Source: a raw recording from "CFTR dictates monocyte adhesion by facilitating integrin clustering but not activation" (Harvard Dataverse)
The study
The authors ask how CFTR, the protein mutated in cystic fibrosis, bears on monocyte adhesion. This assay records monocytes in a flow chamber on three experiment days, with or without the chemokine CCL2 and with 0, 10 or 50 µM CFTR inhibitor. The paper describes a P-selectin and ICAM-1 coating.

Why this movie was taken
It is one unselected field of many, from 8 September 2022, with CCL2 and 10 µM inhibitor (compound and timing not recorded). No addition during filming is recorded. Cell source, shear stress and time since perfusion began are unknown; 'Rolling' names the assay, not each cell's behaviour. Greyscale is transmitted light with DIC-like relief; nothing is fluorescent and integrins are not labelled. Dark bands at top and bottom appear to be channel walls. Flow is inferred to run right to left. Single panel, 512 x 512 px, about 0.97 µm per pixel (inferred). 200 frames, 0.3 s apart, 0 to 59.7 s (timing from the authors' sheets); every third raw frame, no registration or shading correction. Cell density differs between fields, so one field cannot establish a treatment effect.

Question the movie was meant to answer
How do monocytes move along, or attach to, the coated surface under flow with CCL2 and 10 µM CFTR inhibitor?

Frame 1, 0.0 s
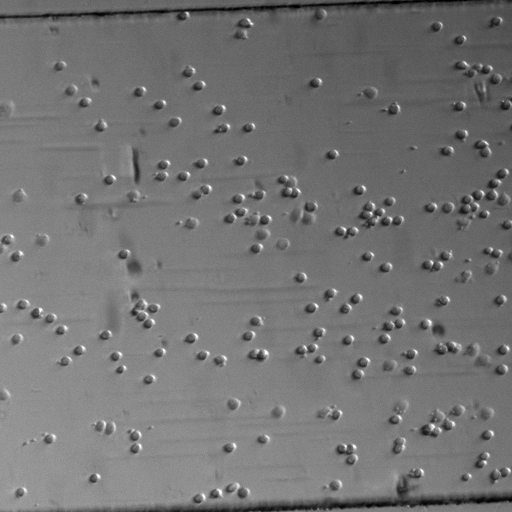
The monocytes here are meeting a stand-in for inflamed vessel wall: a surface described as carrying P-selectin and ICAM-1, with CCL2 present. In other work, P-selectin catches PSGL-1 on passing leukocytes through short-lived bonds that let cells tether and roll. CCL2, acting through CCR2, then switches β2 integrins such as LFA-1 to a high-affinity state that grips ICAM-1 and stops the cell, and firmly held cells may spread. The experiment asks how monocytes move or hold under flow when CFTR is inhibited at 10 µM; this field alone cannot show what the inhibitor does.

Well over a hundred cells already lie at the surface, so capture began before filming. Most are compact, sharply outlined and high in relief, as expected of rolling or recently arrested monocytes that have not spread. A minority are broader, flat and low in contrast, probably spread and firmly adherent, though damaged cells could look similar; several have small blebs or fragments beside them. Cells are denser toward the inferred upstream side, many in pairs and clusters, perhaps because bound monocytes help capture others or slow the local flow. Faint streaks along the channel may be fast, unbound cells blurred by motion. One frame cannot separate rolling from arrest; displacement will.

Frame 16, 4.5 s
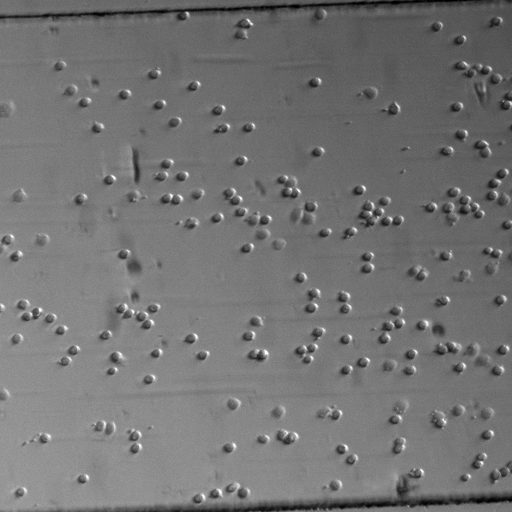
Displacement now separates the monocytes into behaviours. Most hold their place or creep only a few micrometres, while a substantial minority of compact cells travel leftward, the inferred downstream direction. Several cover about 14 to 18 µm in 4.5 s, and two cover roughly 33 µm, about 7 µm/s. This slow translation fits rolling: P-selectin bonds with PSGL-1 probably break at the rear as new ones form at the front, so each cell is braked far below the speed of the streaks, likely free cells.

Most broad, flat cells stay put, strengthening the reading that they are firmly attached. For stationary compact cells, integrin-ICAM-1 arrest is plausible, but a long pause looks the same over this interval.

Neighbours can roll together, as one pair does. Another small group crept, then seems to have broken loose after 3.0 s. What is probably the same group reappears about 125 µm downstream by 3.6 s and then slows sharply, suggesting detachment and recapture.

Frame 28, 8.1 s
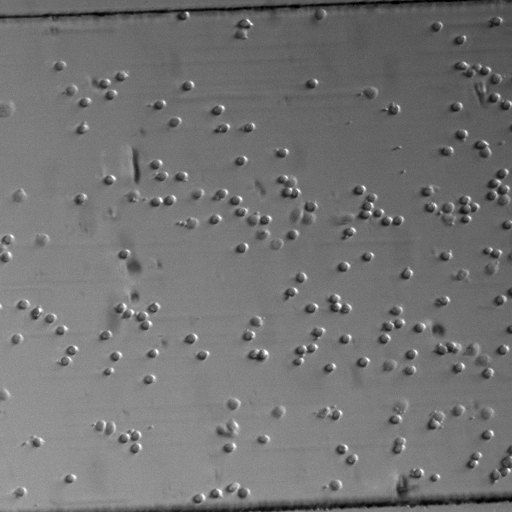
Adhesion here is reversible, with monocytes slipping, pausing and re-bonding under flow. One cell, nearly stationary beside its neighbour until about 5.7 s, then accelerates downstream, covering some 20 µm while the neighbour holds. Its stillness was therefore a pause, probably a cluster of P-selectin bonds giving way, rather than lasting integrin arrest. Others roll about 22 to 35 µm in 3.6 s, roughly 6 to 10 µm/s.

Attachments also fail abruptly. A smeared shape just downstream of a cluster at 8.1 s is probably a member that has just broken free, and a small creeping group lurches about 50 µm after 7.5 s. A rolling pair of compact cells parts between 4.8 and 5.1 s: one is swept off, with a streak downstream, while its partner brakes almost to a stop. Touching cells can thus differ sharply in how many bonds hold them.

Capture continues too: by 7.5 s a new cell has joined a bound pair, consistent with neighbours aiding capture. Most cells still hold.

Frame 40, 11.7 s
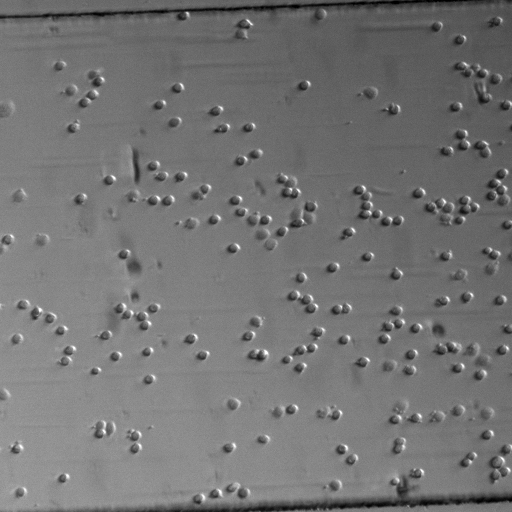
Bound monocytes now shape how others travel, as cells peel away from one neighbour and brake beside the next. Two members of a trio leave the third by 8.7 s, roll slowly to a stationary cell downstream, pass it, then skip about 15 µm together between 10.5 and 11.1 s before slowing again. By 11.7 s a newcomer sits against the trio member left behind. Neighbours may catch cells through L-selectin and PSGL-1, as known from neutrophils [PMC3392659], or simply shelter them from flow.

New bonds can brake a cell within seconds. A monocyte that appears beside a bound cluster at 9.3 s slows from roughly 17 to 3 µm/s by 11.7 s as it nears a pale cell, probably as selectin bonds multiply; integrin engagement would look the same, and it has not fully stopped.

Elsewhere a compact cell slips off a pale partner that holds. The small group that lurched after 7.5 s is recaptured, creeps about 35 µm while its cells roll over one another, and is gone by 10.8 s, so that second hold failed too. No cell clearly spreads.

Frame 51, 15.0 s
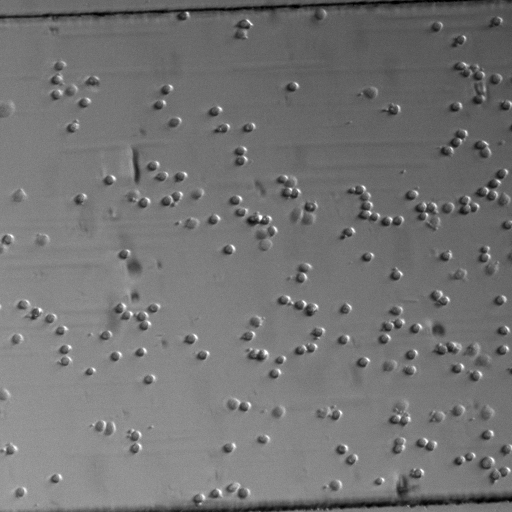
Bound monocytes keep acting as brakes, but contact rarely makes a stop permanent. One monocyte rolls at about 12 µm/s into a stationary cell, slows to roughly 3 µm/s between 12.9 and 13.8 s, then works around it and is moving on by 15.0 s. The neighbour barely shifts, so it probably obstructs, shelters or briefly tethers the roller.

Travel is stop-and-go. A cell creeping until 13.2 s skips about 17 µm in 0.6 s, then creeps again, as expected if a few load-bearing selectin bonds fail together and new ones form. Another nearly still until 12.3 s speeds up and comes alongside a held cell by 15.0 s.

Partners also differ in grip: one member of a pair rolls about 24 µm into the next group while the other holds. A compact cell leaves a pale cell after 13.2 s and is beside another, roughly 40 µm downstream, by 14.4 s. Most cells hold, without clear spreading; integrin arrest remains possible but unproven.

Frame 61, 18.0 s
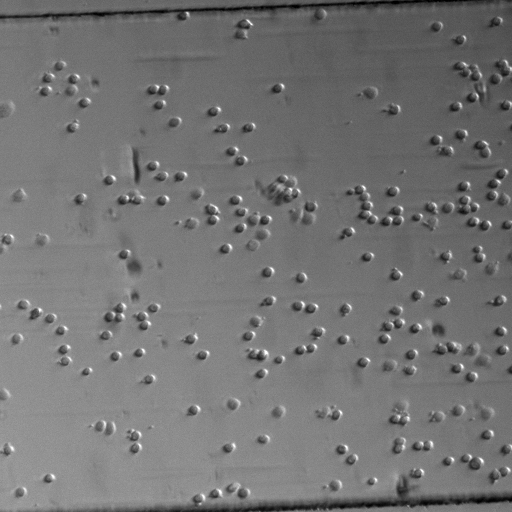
Monocytes can re-brake on the coated surface alone, so neighbours help but are not needed. One compact cell leaves its holding partner and skips about 25 µm by 15.6 s, then slows to roughly 5 µm/s with nothing beside it. Another stays with a pale cell until 16.5 s, then probably the same cell sits about 40 µm downstream at 17.1 s and hardly moves through 18.0 s. Selectin bonds probably fail together and re-form; fresh integrin arrest could also explain the second stop, but 0.9 s is too short to tell.

Contact still slows cells: a monocyte rolling at about 12 µm/s reaches the end of a bound chain by 16.5 s and drops to 4 µm/s or less.

At 18.0 s a blurred clump, probably several cells, overlies a bound cluster where none was at 17.4 s. It may be colliding or merely passing above; capture is unproven. Most cells hold, without clear spreading.

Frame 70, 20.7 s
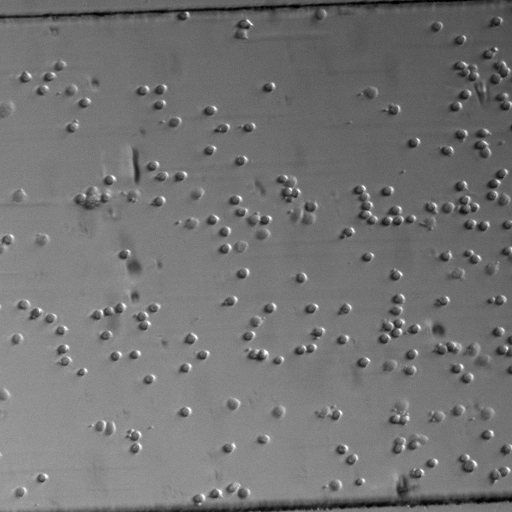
Cells that travel as an aggregate can snag on bound monocytes, but the anchorage fails within seconds. The clump that appeared at 18.0 s was not simply passing above: it slides about 20 µm off the bound cluster by 18.6 s, lodges against a single held cell and stays nearly still from 18.9 to 19.8 s. It then tears free, covering roughly 85 µm between 20.4 and 20.7 s, and reaches another bound group. A large aggregate catches more drag, probably through too few bonds to hold it. The cells it first hit stay put, but one bound cell along its route is gone by 20.4 s, probably knocked loose or carried off.

Single cells continue their stop-and-go. One creeps until 19.8 s, skips about 30 µm by 20.4 s and slows again. Another, nearly still until 18.9 s, then rolls at about 15 µm/s while its partner holds, so its stillness too was a pause. Most cells hold, without clear spreading.

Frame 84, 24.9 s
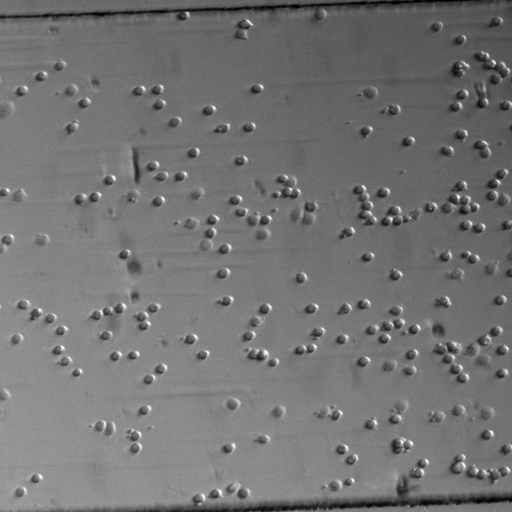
A neighbour's grip on a monocyte can swivel before it fails. One member of a side-by-side pair below a pale cell swings around its partner by 23.4 s, breaks away about 14 µm downstream and, between 24.3 and 24.9 s, hardly moves with nothing beside it. Probably a few remaining bonds act as a pivot until flow snaps them; fresh selectin bonds, or integrins, then hold it, though 0.6 s cannot show arrest.

Bound groups lose and gain cells at once. The top cell of a chain skips about 13 µm by 21.3 s, then slows to 5 µm/s alone, and a member of the cluster below departs after 24.3 s. A newcomer lodges against a bound group by 21.3 s and stays for at least 3.6 s.

The aggregate that snagged at 20.7 s is gone by 21.6 s, leaving two cells, so its anchorage failed again. Another pale cell probably slid some 34 µm past a held compact cell. Most cells hold without widening, but one held chain member has steadily lost about a third of its relief since the start, so it may be flattening, or damaged.

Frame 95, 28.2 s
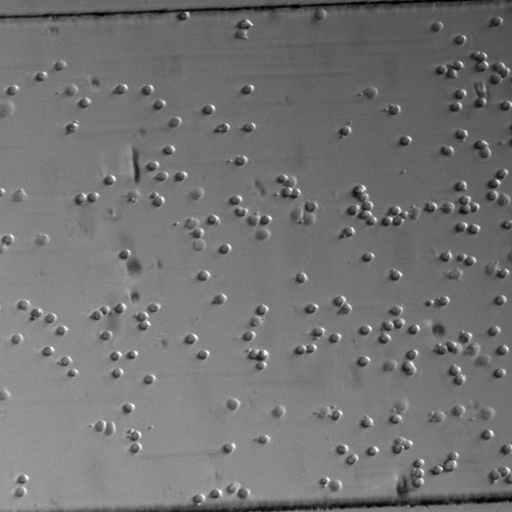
Bound groups are coming apart cell by cell, so cohesion between monocytes is often too weak to outlast differences in their grip on the surface. A compact clump loosens from 26.1 s; one member leaves, skips about 12 µm by 27.6 s, then slows to roughly 7 µm/s with nothing beside it. Near the channel wall, a chain loses its middle members, and cells, probably the same ones, now lie along and beside a pair downstream.

Some escapees lodge again at once. A monocyte leaves its cluster after 26.4 s, covers about 26 µm in 1.2 s, then stops against a held cell and partly overlaps it by 28.2 s. Another skips 13 µm, slows sharply on reaching its neighbour and edges around it. New selectin bonds or obstruction and shelter could each brake them.

A pale cell creeps about 8 µm with a compact companion, so pallor alone does not mean spreading. Most cells hold; integrin arrest remains unproven.

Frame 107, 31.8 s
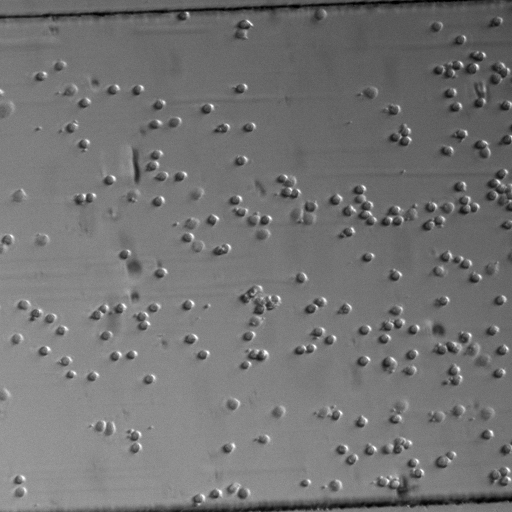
Aggregates of monocytes keep catching on bound cells, and again the hold is brief. By 30.0 s a clump of probably five or more cells has lodged around a single held cell. It creeps for about 1.2 s, then shifts some 45 µm between 31.2 and 31.8 s and meets the top of a bound chain. The held cell stays behind, so its own bonds to the surface probably outlasted those linking it to the clump.

Contact also gathers smaller groups. A pair seen beside a held cell at 29.4 s skips about 20 µm by 30.0 s, slows to roughly 10 µm/s, and by 31.8 s clusters around another cell, which does not move. Bridging bonds or shelter could explain the braking.

Smooth rolling persists alone: one cell leaves its cluster and covers about 23 µm in 3.6 s. A pale cell, still until 30.0 s, slides roughly 12 µm and pauses, so pallor again fails to indicate firm spreading. Most cells hold; integrin arrest remains unproven.

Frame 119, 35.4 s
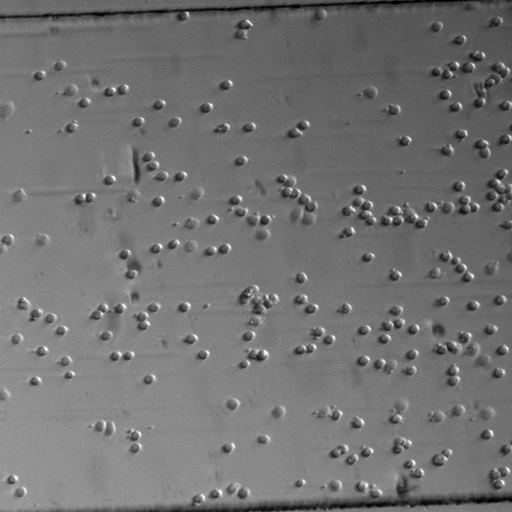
An aggregate can stay anchored when enough monocytes share the load. The clump that met the top of a bound chain at 31.8 s remains there, nearly still, for the whole 3.6 s, so its hold is not always brief, as I implied. Contacts with chain members probably spread the drag over more bonds.

Small groups can also brake on the coated surface alone. Two members of a trio break away, and a pair, probably the same cells, appears about 85 µm downstream by 33.0 s and slows sharply. One cell swings over the other, both pause until 34.8 s, then the lower swings ahead, as if alternating grips act as pivots.

One monocyte, creeping until 33.6 s, rolls about 28 µm in 1.8 s, working over a held cell to lodge between two groups. Another leaves its partner, skips roughly 45 µm and slows to about 3 µm/s; a newcomer takes its place by 34.2 s. Selectin rebinding suffices to explain these stops; integrin arrest remains unproven.

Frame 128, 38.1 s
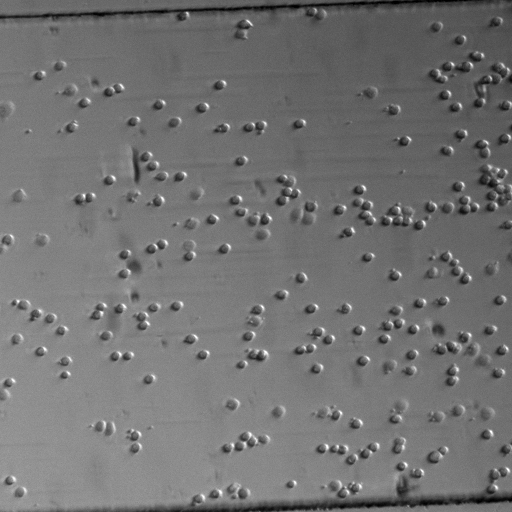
Aggregates of monocytes are lost from their anchors and lodge again, so extra contacts delay release without securing it. The clump held at the top of the chain slips off by 36.3 s, pauses about 25 µm downstream until 36.6 s, then strings out against another cell and is gone by 37.8 s. My idea that load-sharing could keep it anchored therefore held only for some seconds; the chain's own cells stay.

Another clump strikes a bound group by 36.3 s and leaves after 36.6 s, pushing one of that group's cells slightly downstream. Three or so of the clump's cells lodge about 95 µm on, between two held cells, by 37.8 s. Two more cells settle against the struck group only at 37.2 s, after the clump has gone; one probably came from the cluster just upstream, whose third member was working loose.

One monocyte leaves a pale neighbour, swings beneath a held cell, then skips about 35 µm between 37.8 and 38.1 s, consistent with its last bonds snapping. Upstream, a new clump joins a bound cluster by 37.8 s. Most cells hold, without clear spreading.

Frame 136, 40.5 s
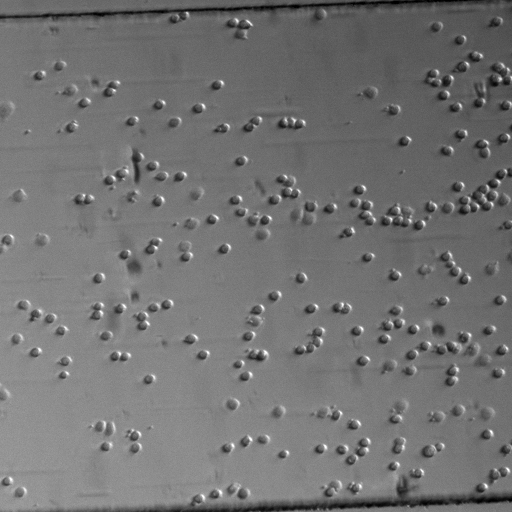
Losing an aggregate remodels the bound group it leaves. The upstream clump that had joined a cluster is smeared at 39.0 s and largely gone by 39.3 s, with streaks downstream, so probably its few surface bonds failed nearly together. The cells left behind shift roughly 10 to 20 µm and, by 39.6 s, pack against the held group downstream as an oblique double row that persists to 40.5 s. That group barely moves, so it probably acts as a barrier or shares load; contacts could also be selectin bridges.

One monocyte rolls onto a held cell, works over it, and nearly pauses from 39.3 to 39.6 s. It then skips about 45 µm and lodges against another cell by 40.2 s. Two newcomers likewise catch beside a lone held cell. A monocyte, probably from a row near the lower wall, instead skips about 40 µm and slows to roughly 6 µm/s alone, so neighbours remain dispensable for braking. Most cells hold, without clear spreading; integrin arrest remains unproven.

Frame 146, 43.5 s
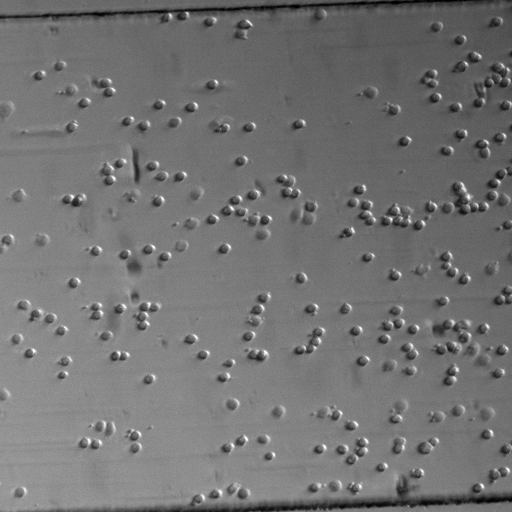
Monocytes keep handing one another along the surface, with each contact usually only delaying release. Two members of a three-cell row reach the pair downstream by 42.0 s and pass it by 42.6 s to meet another held cell. By 43.5 s they are gone, as is one of that pair, with a smear left over the held cell. Probably all three broke loose as their few shared bonds failed.

The oblique double row seen at 40.5 s was a temporary arrangement: several cells now stack steeply against a held cell, about 20 µm downstream.

Elsewhere a monocyte swings over its partner, skips roughly 40 µm between 41.1 and 42.0 s, then creeps at 3 to 4 µm/s with no cell touching it. Another climbs over a held cell and rolls on. One leaves its cluster and rolls at about 7 µm/s, as selectin bonds turning over would allow. Newcomers still join bound groups upstream. Most cells hold, without clear spreading; integrin arrest remains unproven.

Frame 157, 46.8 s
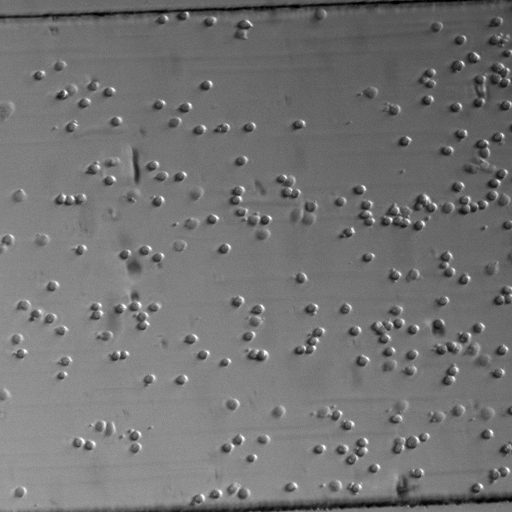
Bound groups again pass cells downstream in relay, with held cells as waypoints. The steep stack creeps off its held cell, works across a pale cell that stays put, and by 46.8 s has lodged against the next held compact cell, about 35 µm on. Roughly 10 µm/s while touching other cells suggests selectin bonds turning over, with neighbours adding drag or shelter. In another dense group, two or so cells, probably from a clump just upstream, join a cluster by 45.6 s and lie on its downstream edge by 46.8 s. Newcomers held beside a chain from about 44.7 to 46.2 s are smeared shapes downstream at 46.8 s, probably just broken free.

One monocyte, probably the source of a smear over a held cell at 43.5 s, sits about 20 µm beyond it from 44.1 s and barely moves through 46.8 s with nothing touching it. Integrin arrest is possible there, but earlier pauses this long failed. Most cells hold, without clear spreading.

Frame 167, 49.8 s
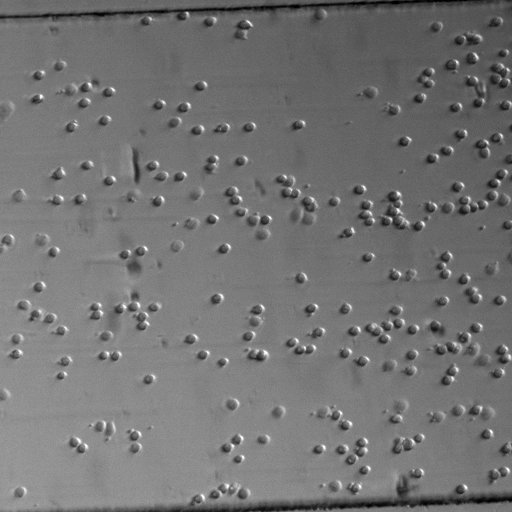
Groups of monocytes still break up and re-lodge downstream. The shapes smeared at 46.8 s had indeed broken free: by 47.4 s they lodge around a held cell. By 48.3 s only one companion remains beneath it, and that cell slips about 13 µm by 49.8 s. Two cells, possibly from that group, reach another held cell nearly 200 µm downstream by 48.3 s and move past it as a pair.

The steep stack's newest hold fails too. It creeps about 28 µm onto the next cluster, probably shedding one member, since a newcomer overlaps a held cell farther along by 49.2 s. At the upstream edge, a pair pauses until 48.3 s, then rolls at about 14 µm/s while its partner holds.

Contact does not always brake: one monocyte rolls past a held cell without pausing, perhaps too loosely linked to be tethered. Another rolls alone at about 6 µm/s, consistent with selectin turnover. Most cells hold without clear spreading; integrin arrest remains unproven.

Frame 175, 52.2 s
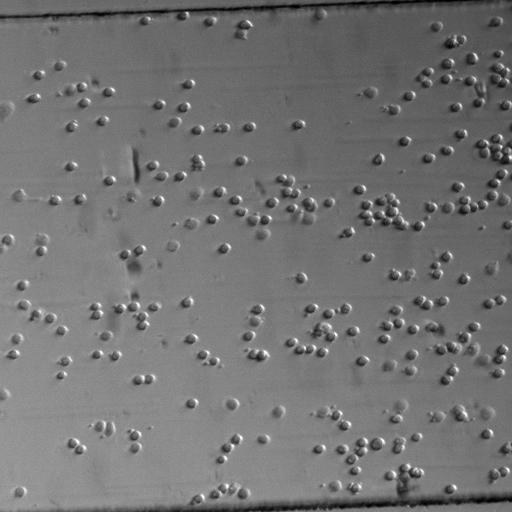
Held monocytes keep acting as waypoints, and groups can pass over one without dislodging it. A pair covers about 25 µm between 50.1 and 50.7 s, climbs over a held cell, then drops to roughly 10 µm/s on the far side, still paired. Another pair lingers by a held cell until 51.3 s, and by 51.9 s several cells, probably including it, have packed around the next one, some 30 µm downstream. Shared bonds probably hold the travellers together while selectin bonds turn over beneath them.

Bound groups are also growing: one fills its central gap by 51.9 s, and newcomers pack around held cells at the upstream edge. Contact can still be brief, as a newcomer touching a pair at 51.9 s is probably the cell lying about 40 µm beyond it 0.3 s later.

The surface alone also captures: two monocytes appear far from others by 51.0 s, and the one remaining barely moves through 52.2 s. Most cells hold, without clear spreading; integrin arrest remains unproven.

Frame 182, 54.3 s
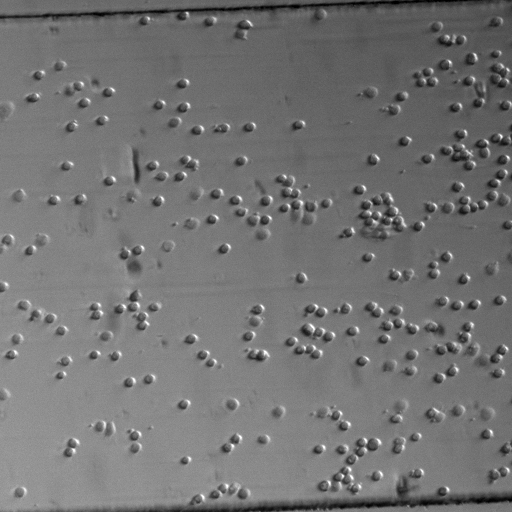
Monocytes still travel in small groups, and held cells again slow them without being dislodged. A pair breaks away from a third cell, skips roughly 35 µm between 52.2 and 52.8 s to a held cell, then stays together and creeps past it at about 8 µm/s through 54.3 s. Bonds within the pair probably outlast those tethering it to the surface, which fail and re-form.

The upstream-edge group that had just grown is already giving cells up. By 53.4 s several cells, probably released from it, have lodged beside a held cell downstream and slowed to a creep. Near the lower wall, a small cluster disperses, and probably its members gather around a pale cell some 50 µm on.

A monocyte creeping alone until 53.7 s skips about 20 µm by 54.0 s, then slows with no neighbour. A smeared clump under the largest bound group at 54.3 s may be arriving or passing; capture is unproven. Most cells hold, without clear spreading; integrin arrest remains unproven.

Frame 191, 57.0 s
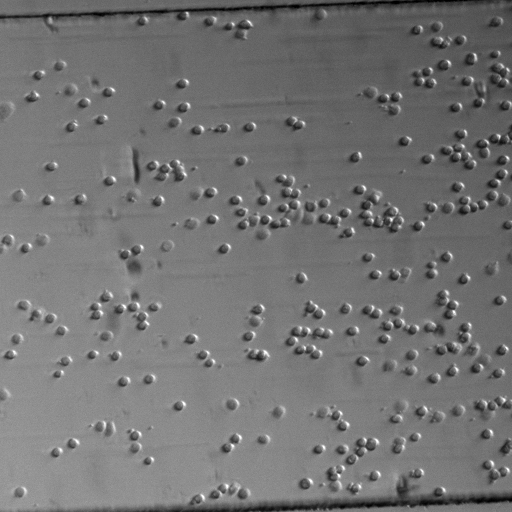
Aggregates of monocytes are shedding cells as they go, and those cells can hold where the rest could not. The clump under the largest bound group was indeed in contact: it barely moves between 54.3 and 54.6 s, then shifts about 40 µm by 55.2 s. A pair, probably shed from it, stays nearly still in the gap to the next group from 55.2 to 57.0 s, while the remainder reaches that group by 55.8 s and creeps on. With a third arrival by 56.4 s, single cells now almost bridge the two groups. The pair probably faces less drag once freed; selectin bonds or integrins could hold it.

One newcomer beside a held cell rolls off at about 6 µm/s; another cell swings beneath its neighbour and slows. A lone monocyte, still until 56.1 s, slips about 16 µm, so its stillness was a pause. Upstream, several newcomers line up around a pale cell by 55.8 s. Most cells hold; integrin arrest remains unproven.

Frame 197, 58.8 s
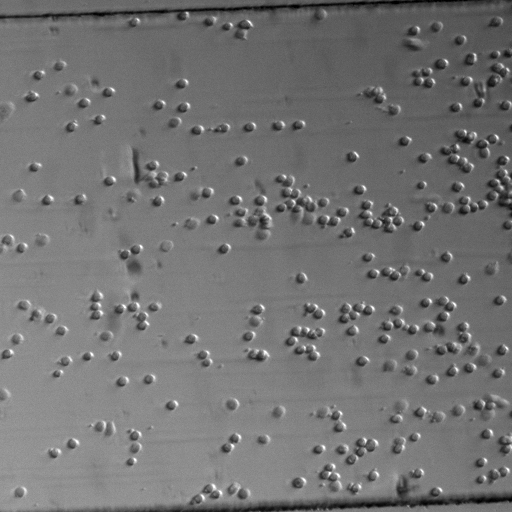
Held monocytes are again loading up with cells from passing groups, then losing them. Several cells lodge against the held cell at the top of a bound group by 57.3 s and slide off after 57.6 s. They cover roughly 25 µm in 0.3 s, then reach the next bound group by 58.2 s and nearly pause. The first held cell stays, so its surface bonds probably outlasted its links to them.

Capture continues alongside. Newcomers fill the gap between a lone held cell and a pair by 57.9 s and remain through 58.8 s, while others pack the upstream edge by 58.5 s. Two cells roll onto a pale cell, perhaps braked by contact or shelter.

One member of a pair swings around its partner to lead, as if pivoting on residual bonds. Another leaves its partner at about 7 µm/s, and a lone cell rolls at about 9 µm/s, consistent with selectin turnover without neighbours. Most cells hold, without clear spreading; integrin arrest remains unproven.

